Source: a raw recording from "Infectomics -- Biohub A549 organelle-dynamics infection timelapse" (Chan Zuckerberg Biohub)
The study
Live A549 human lung adenocarcinoma cells carrying a fluorescent organelle reporter are imaged in 3D over time on Mantis, a label-free and light-sheet fluorescence microscope, uninfected or infected with Zika or dengue virus. For this marker the record lists uninfected and dengue (MOI 5) fields.

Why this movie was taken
It is one of 12 uninfected control fields (wells B1 and B4; this is B1), for comparison with dengue wells; no virus or vehicle was added. It was not chosen for what it shows and may be uneventful. Top panel: fluorescence, green = TOMM20 (mitochondria). A viral sensor (magenta) is listed, but this well shows only background there, so its cells appear to lack it. No channel reports infection. Bottom panel: label-free phase of the same field, one plane. 33 frames, 28.3 min apart, 3.5 to 18.58 h after the other wells were infected; 0.178 µm per pixel. Fluorescence was not recorded in frame 29. Fluorescence is a projection that may not span the cells' whole depth, shown at gamma 0.7 with fixed contrast; the brightest parts can saturate. Bleaching, drift and focus are uncorrected. Fields of one well can overlap.

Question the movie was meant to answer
How, if at all, do the distribution, shape and brightness of mitochondria, and the cells themselves, change over about 15 h without infection?

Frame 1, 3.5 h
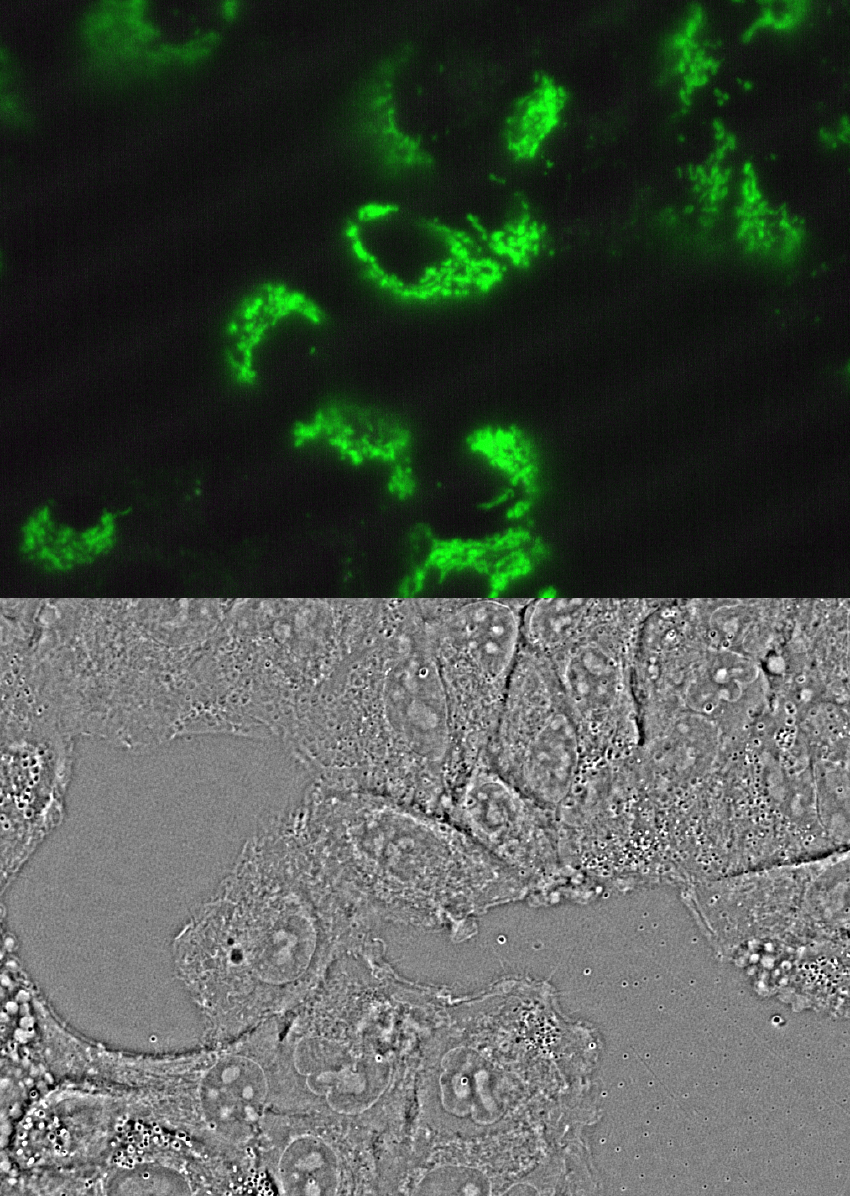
These are A549 cells, an epithelial line from a human lung adenocarcinoma, growing as a patchy sheet. TOMM20 is a receptor of the outer-membrane complex that imports proteins into mitochondria, so the reporter outlines the organelles but does not measure their respiration. Mitochondria normally divide, fuse and travel, mainly along microtubules in mammalian cells, which spreads the network or gathers it near the nucleus. This uninfected well shows how much that arrangement drifts by itself, the baseline for judging dengue.

The cells are spread and attached, with intact nuclear outlines and prominent nucleoli; none is clearly rounded for division or dying. Thin lamellae border two cell-free areas, giving edge cells room to migrate. Mitochondria cluster around nuclei as crescents or a nearly complete ring of short rods and grains, leaving much of the outer cytoplasm unlabelled. In two edge cells the crescent lies on the nuclear side facing open space, perhaps reflecting cell polarity. Grains packed in the brightest clusters cannot be resolved well enough to call the network fragmented. Several cells visible in phase show little TOMM20, probably from uneven reporter expression or mitochondria outside the projected depth. Some cells hold dense groups of granules, possibly lipid droplets or other vesicles, so the population is already varied without virus.

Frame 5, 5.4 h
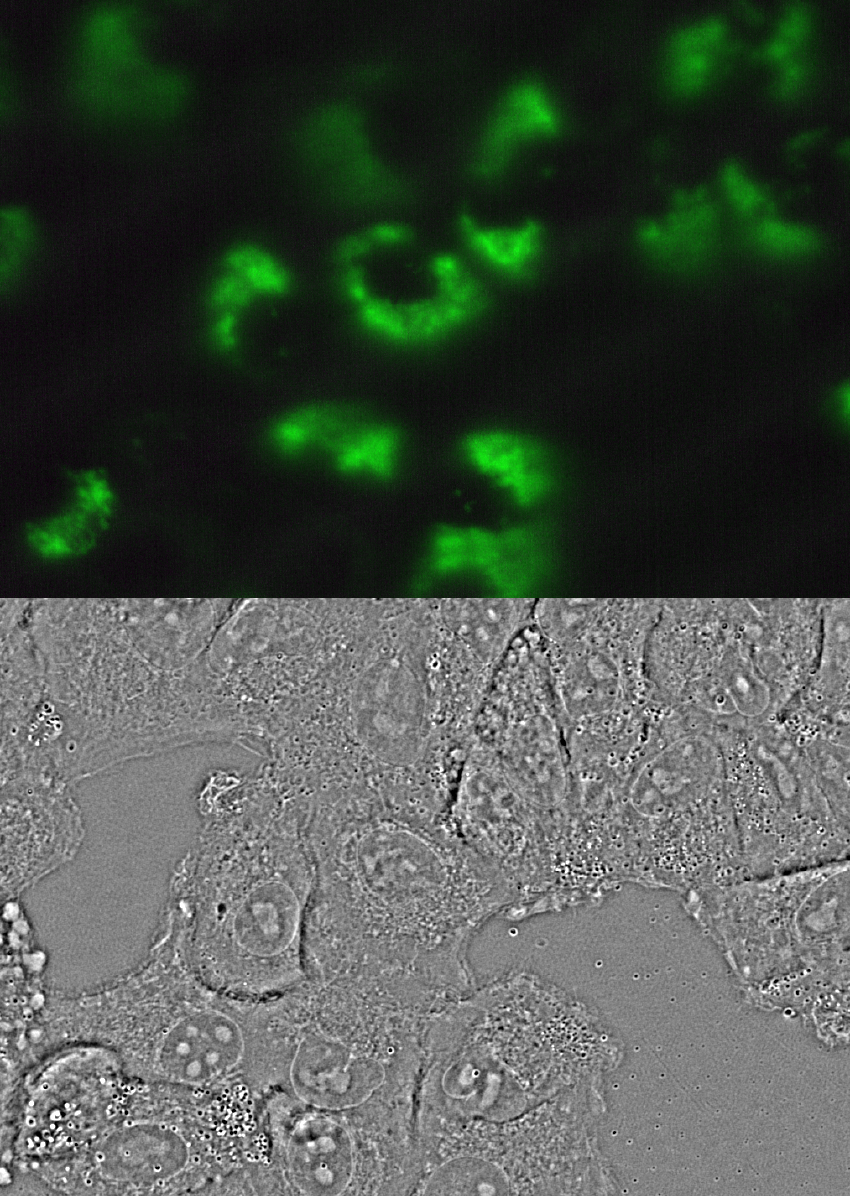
The sheet is closing its gaps, as uninfected epithelial cells commonly do when a free edge lets them migrate. The left-hand gap narrows as lamellae advance into it from several sides, and the cleft between the ring-bearing cell and the cells below it fills in by roughly 14 µm. Actin polymerisation probably drives these protrusions. Ruffles form and retract at the edges, and one now folds up at the tip of the central edge cell. That cell's nucleus has moved about 5 µm toward the gap with its mitochondrial crescent still leading, which fits the polarity idea without proving it.

The mitochondria stay perinuclear. Up to 4.9 h they remain distinct rods and grains, the ring closes more fully around its nucleus, and the small neighbour's cluster separates from it. The present smooth, dimmer clusters are best read as lost fluorescence focus, since phase detail stays sharp, rather than swelling or network collapse. No division or death is evident.

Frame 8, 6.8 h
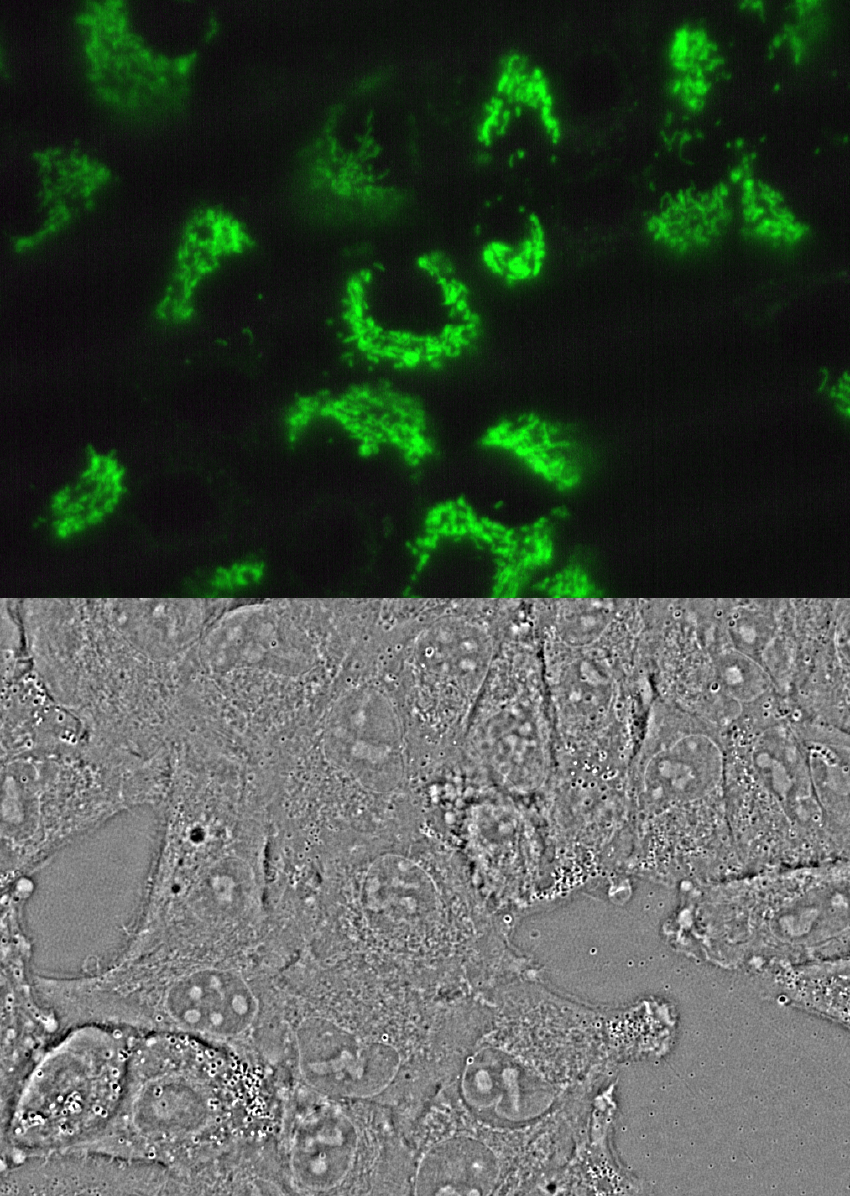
The edge cells keep migrating, and the left-hand gap narrows further as the central edge cell spreads into it. That cell's nucleus advances about 7-8 µm, and its TOMM20 crescent lengthens along the gap-facing side. Its ruffle has collapsed by 6.3 h, and a larger dark sphere then appears inside the cell, possibly a vacuole formed by macropinocytosis. Beside the larger gap, the lower edge cell narrows its broad lamella into a blunt process with a ruffled tip, its mitochondria biased toward that side. Interior cells also have one-sided clusters, so facing a gap cannot be the only cause.

Rods and grains are back by 5.9 h, supporting the focus-loss reading of 5.4 h. The ring's thin far arc then opens into a horseshoe, so perinuclear mitochondria can rearrange within an hour without virus, although some may have left the imaged depth. Clusters remain perinuclear; no division or death is evident.

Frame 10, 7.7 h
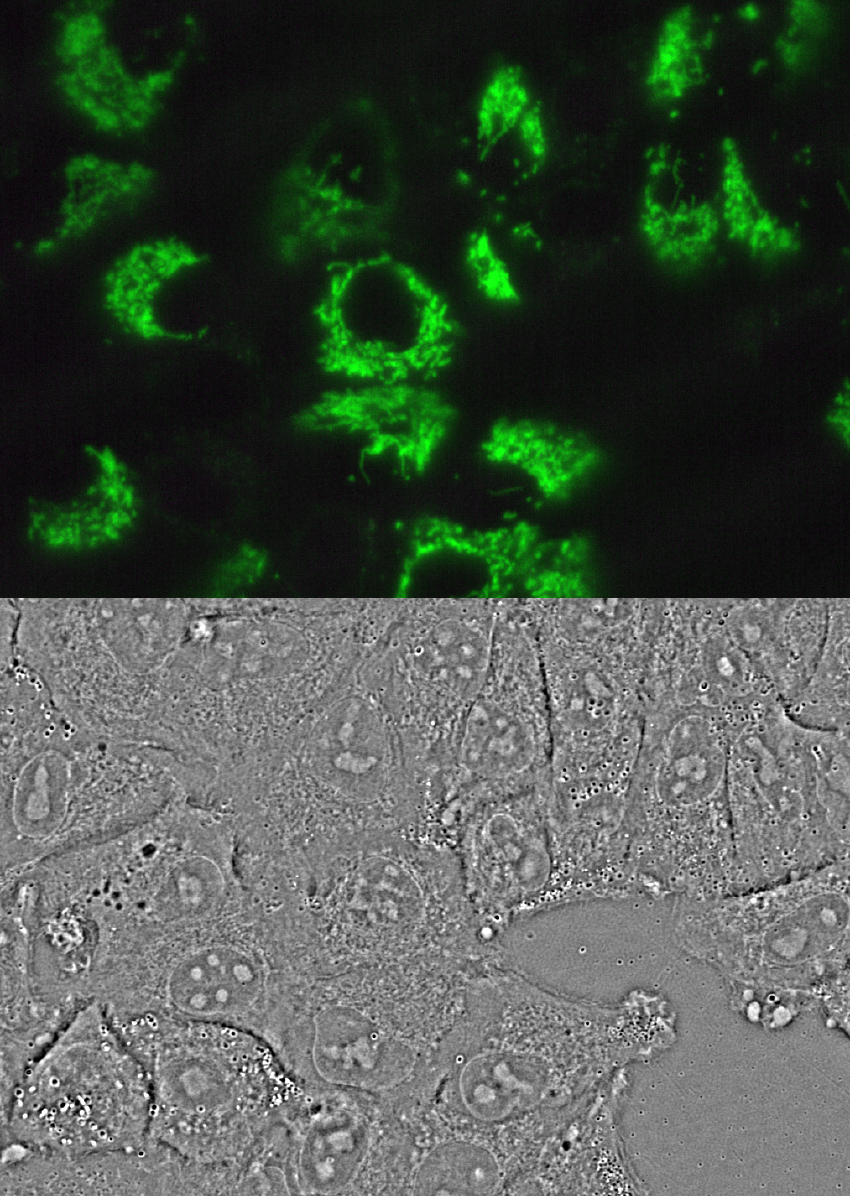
The sheet seals its left-hand gap. The central edge cell does most of the work: its lamella crosses about half of the remaining 20 µm by 7.3 h behind a large ruffle, and no bare substrate is evident at 7.7 h, although the ruffle persists where the cells meet. Several more dark spheres now sit between ruffle and nucleus, which strengthens the macropinocytosis idea, though no uptake was traced. The nucleus follows by 4-5 µm, and the TOMM20 crescent stays ahead while its arms curl around the nucleus. The larger gap barely changes, and the granular cells near both gaps flatten.

The ring-bearing cell stays open at 7.3 h, then regains a thin far arc by 7.7 h. Its opening was therefore reversible, whether mitochondria moved or re-entered the imaged depth. In the cell below it, a few mitochondria now appear as threads several micrometres long, perhaps from fusion or from stretching along microtubules. Clusters remain perinuclear, with no division or death evident.

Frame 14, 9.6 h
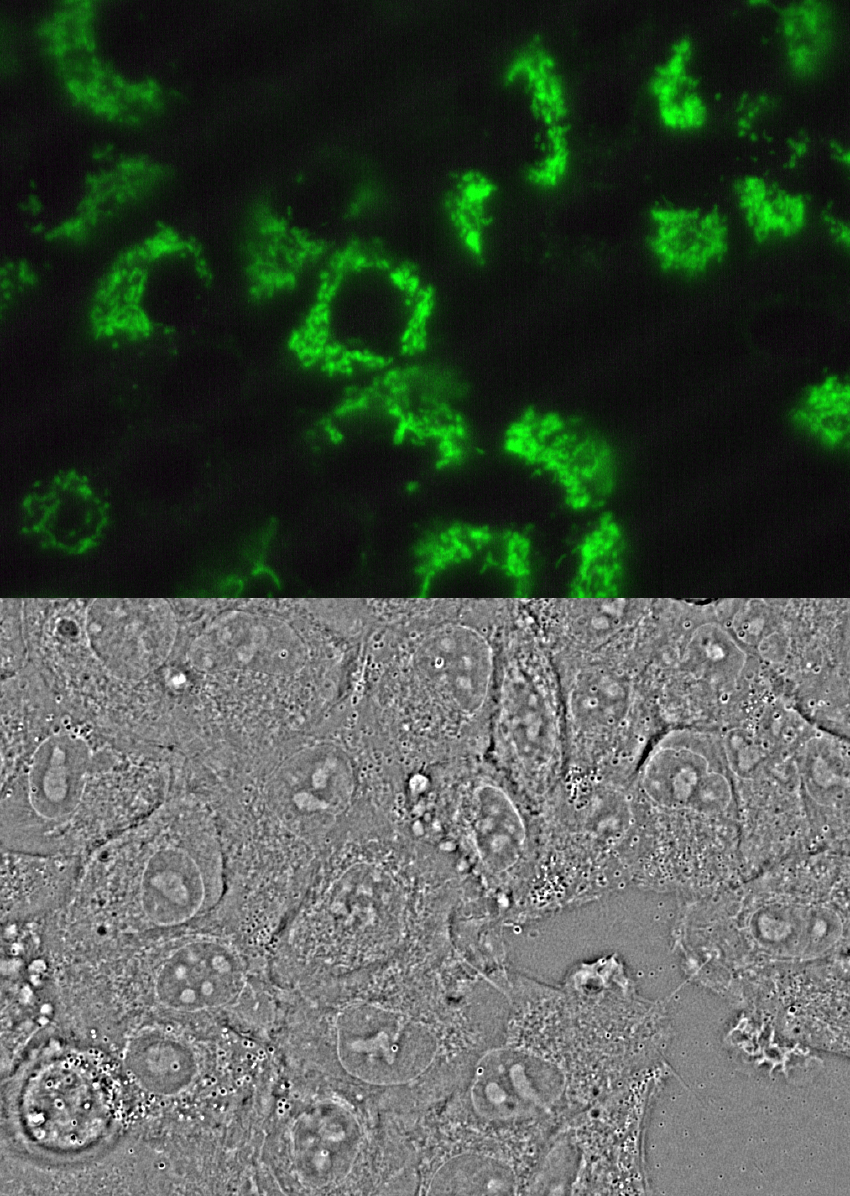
One granular cell at the lower left rounds up by 8.2 h and stays rounded, the first such change here. Its TOMM20 crescent gathers into a compact mass, then a grainy shell around a dim centre by 9.2-9.6 h. Entry into mitosis would explain this, with actomyosin rounding the cell and a spindle excluding mitochondria. No chromosomes or furrow are resolved, however, so detachment or early death after about 1.5 h of rounding remains possible.

In the former gap-edge cell, the dark spheres dwindle to one or two, as macropinosomes would while shrinking or fusing with endosomes. Its nucleus advances about 3 µm, and its crescent arches further around it. At the larger gap, thin strands link the corner of the lower edge cell to the facing cell, probably filopodia or retraction fibres. The cell bodies themselves are still about 8 µm apart at 9.6 h, so the open space is bridged rather than divided, while both margins ruffle.

Elsewhere mitochondria remain perinuclear rods and grains. The ring persists but becomes angular, whereas an upper-right cell's open crescent compacts on one side of its nucleus, further rearrangement without virus.

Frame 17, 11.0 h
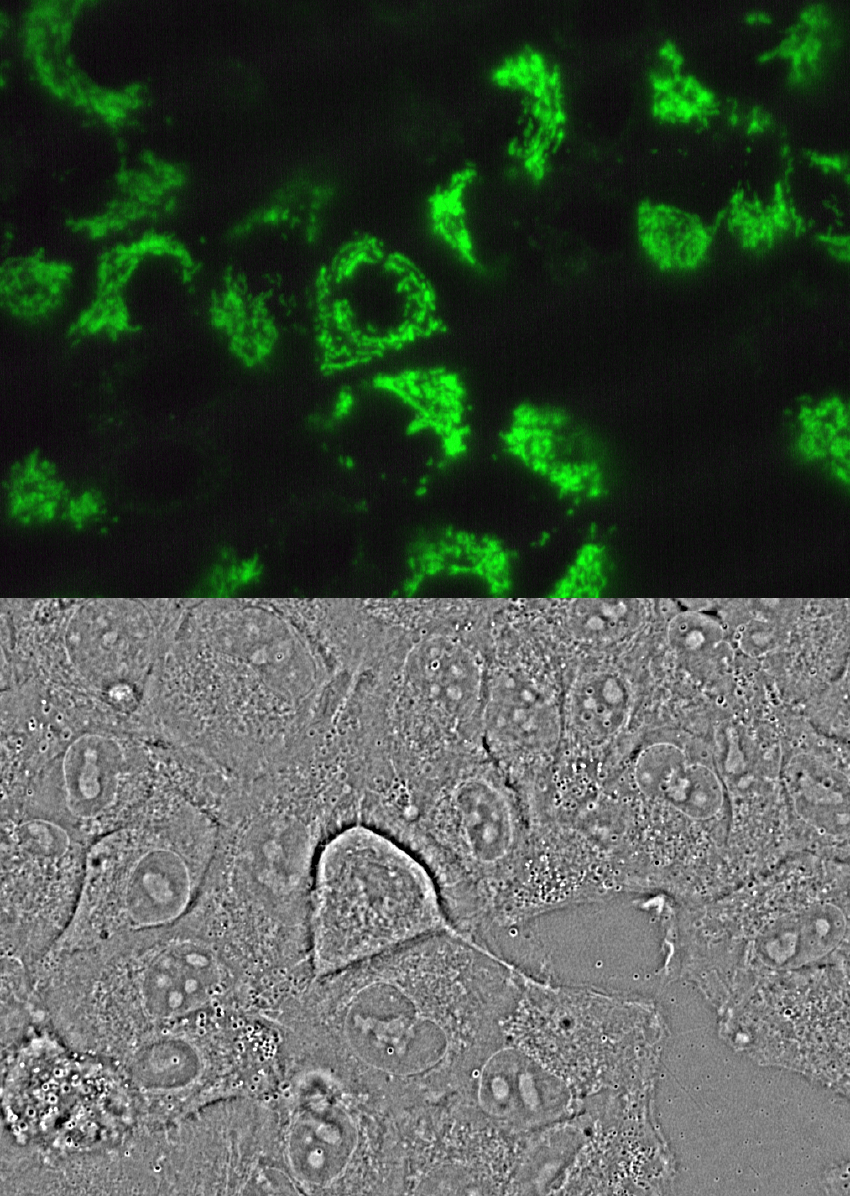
The ring-bearing cell abruptly pulls in between 10.6 and 11.0 h, becoming a thick, sharply bordered body about 25 µm across. Fine fibres along its upper margin and a long strand toward the gap are probably retraction fibres still anchored to old adhesions. Its clear nuclear outline fades and its TOMM20 rods pack around a smaller dark centre, reaching the new borders, as the cytoplasm around them shrinks. Early mitotic rounding fits best, but contraction for migration or early injury remains possible without visible chromosomes.

The lower-left rounded cell most likely divided between 9.6 and 10.1 h. By 10.1 h two adjoining bodies, one flatter and one still rounded, replace the sphere, and each holds its own TOMM20 cluster, as when mitochondria are shared between daughters. The bodies then crowd into one granular, irregular mass by 11.0 h with two clusters still distinguishable. Neither a furrow nor daughter nuclei are resolved. The granules were there long before rounding, so they are weak evidence for death.

At the larger gap, the strands joining the lower edge cell to its facing neighbour are gone by 10.1 h. The two margins come within about 4 µm at 10.6 h and draw slightly apart by 11.0 h, when one fine strand joins them. Mitochondria elsewhere stay perinuclear.

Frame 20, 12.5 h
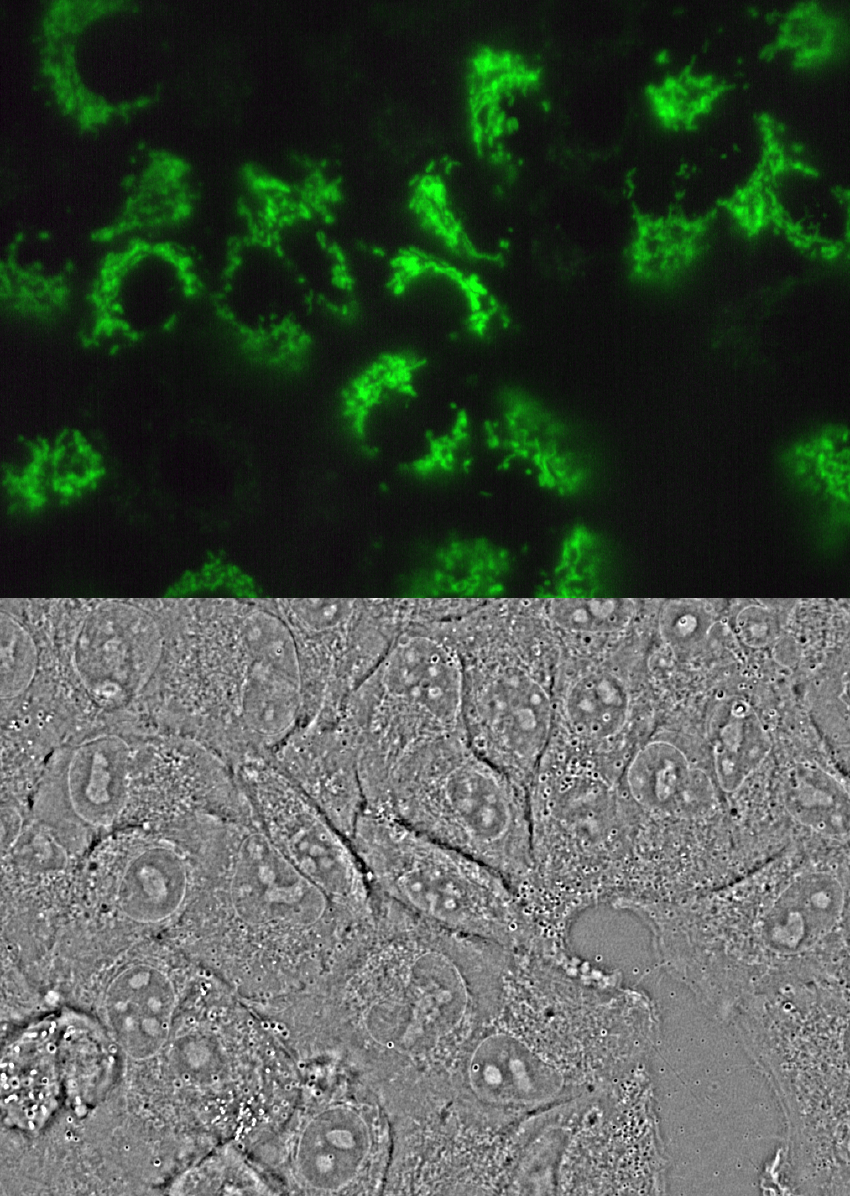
The ring-bearing cell has divided, which settles the 11.0 h reading in favour of mitotic rounding. By 11.5 h it is two small, blebbing bodies side by side, each holding a TOMM20 ring or horseshoe of rods, so both daughters inherit mitochondria. The furrow itself fell between frames. By 12.0 h both daughters elongate, and by 12.5 h they are spindle-shaped with nucleoli visible again, as nuclei rebuild and adhesions reform. The daughter nearer the gap carries a bright crescent, while its sister's share is harder to separate from its neighbours'. Blurred fluorescence at 12.0 h is lost focus.

At the lower left, the granular pair rounds up again at 11.5 h, one body partly overlying its partner. By 12.0-12.5 h a cleft separates two lobes, and at 12.5 h each has its own TOMM20 cluster, one of them a ring around a dim centre. This supports two daughters. Unlike the daughters of the ring-bearing cell, they remain compact more than two hours after separating, so their respreading is delayed, perhaps by stress.

In the cell below the ring-bearing cell's daughters, the crescent splits into two clusters flanking the nucleus. The facing cell's thin lamella spreads across the larger gap, nearly isolating a small pocket.

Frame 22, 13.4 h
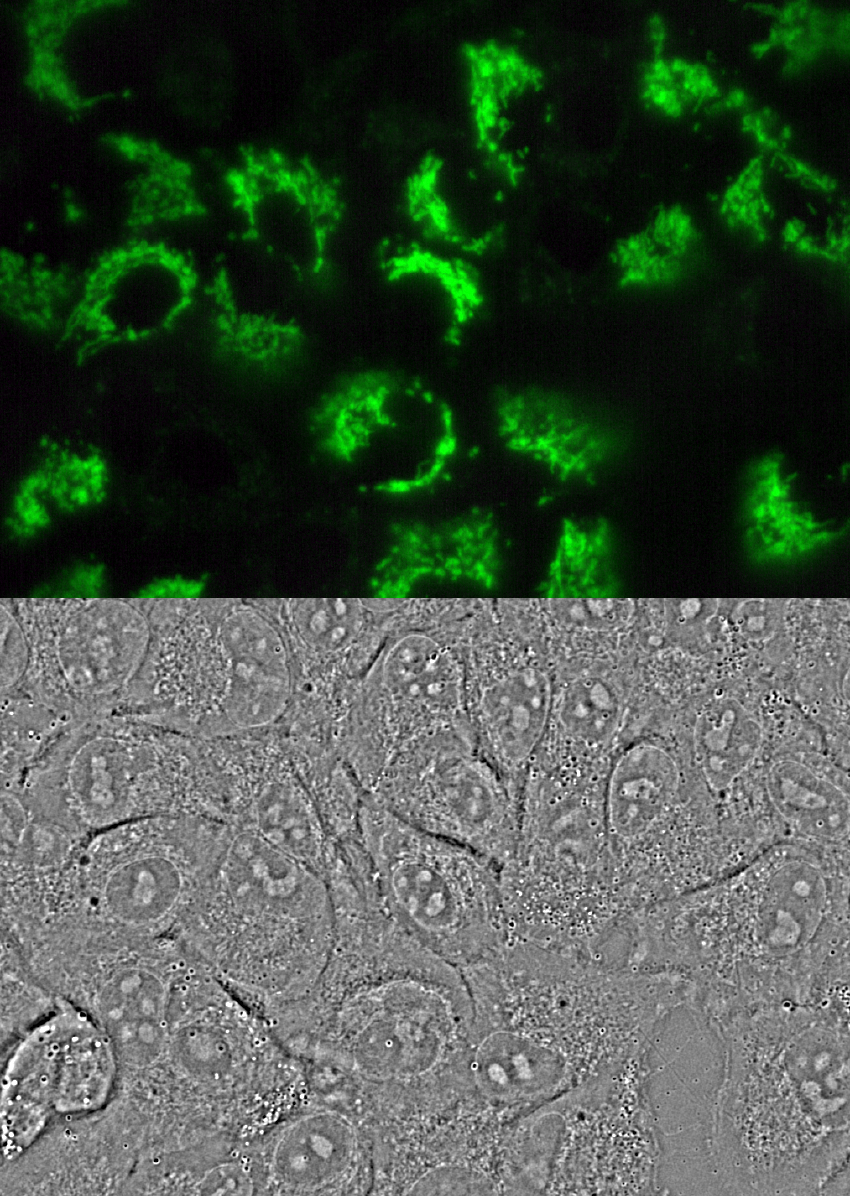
The daughters finish respreading and rejoin the sheet. Both widen from spindles into flatter cells with clear nuclei and nucleoli by 13.4 h, about two hours after division. The sister's mitochondria, hard to separate earlier, now arch around its nucleus, while the gap-side daughter keeps its bright crescent. Both have therefore rebuilt one-sided perinuclear arrangements.

Surrounding lamellae largely cover the small pocket by 12.9 h and leave only a trace at 13.4 h. The remaining larger gap narrows from roughly 17 to 12 µm, mainly because the far-side cell advances, its nucleus entering view with mitochondria gathered on the gap-facing side.

In the cell below the daughters, the smaller cluster draws out into a thin arc around the nucleus. The former gap-edge cell, left of the daughters, closes its crescent into a ring by 12.9 h. That crescent led the nucleus while the cell crossed the left-hand gap, so the ring may reflect lost front-rear polarity now that neighbours surround it.

The two lower-left bodies press together as the cleft between them becomes shallow. Their TOMM20 clusters touch at 12.9 h, but a border still runs between the bodies at 13.4 h. Two closely packed daughters fit best, though phase shows no daughter nuclei clearly enough to exclude incomplete separation.

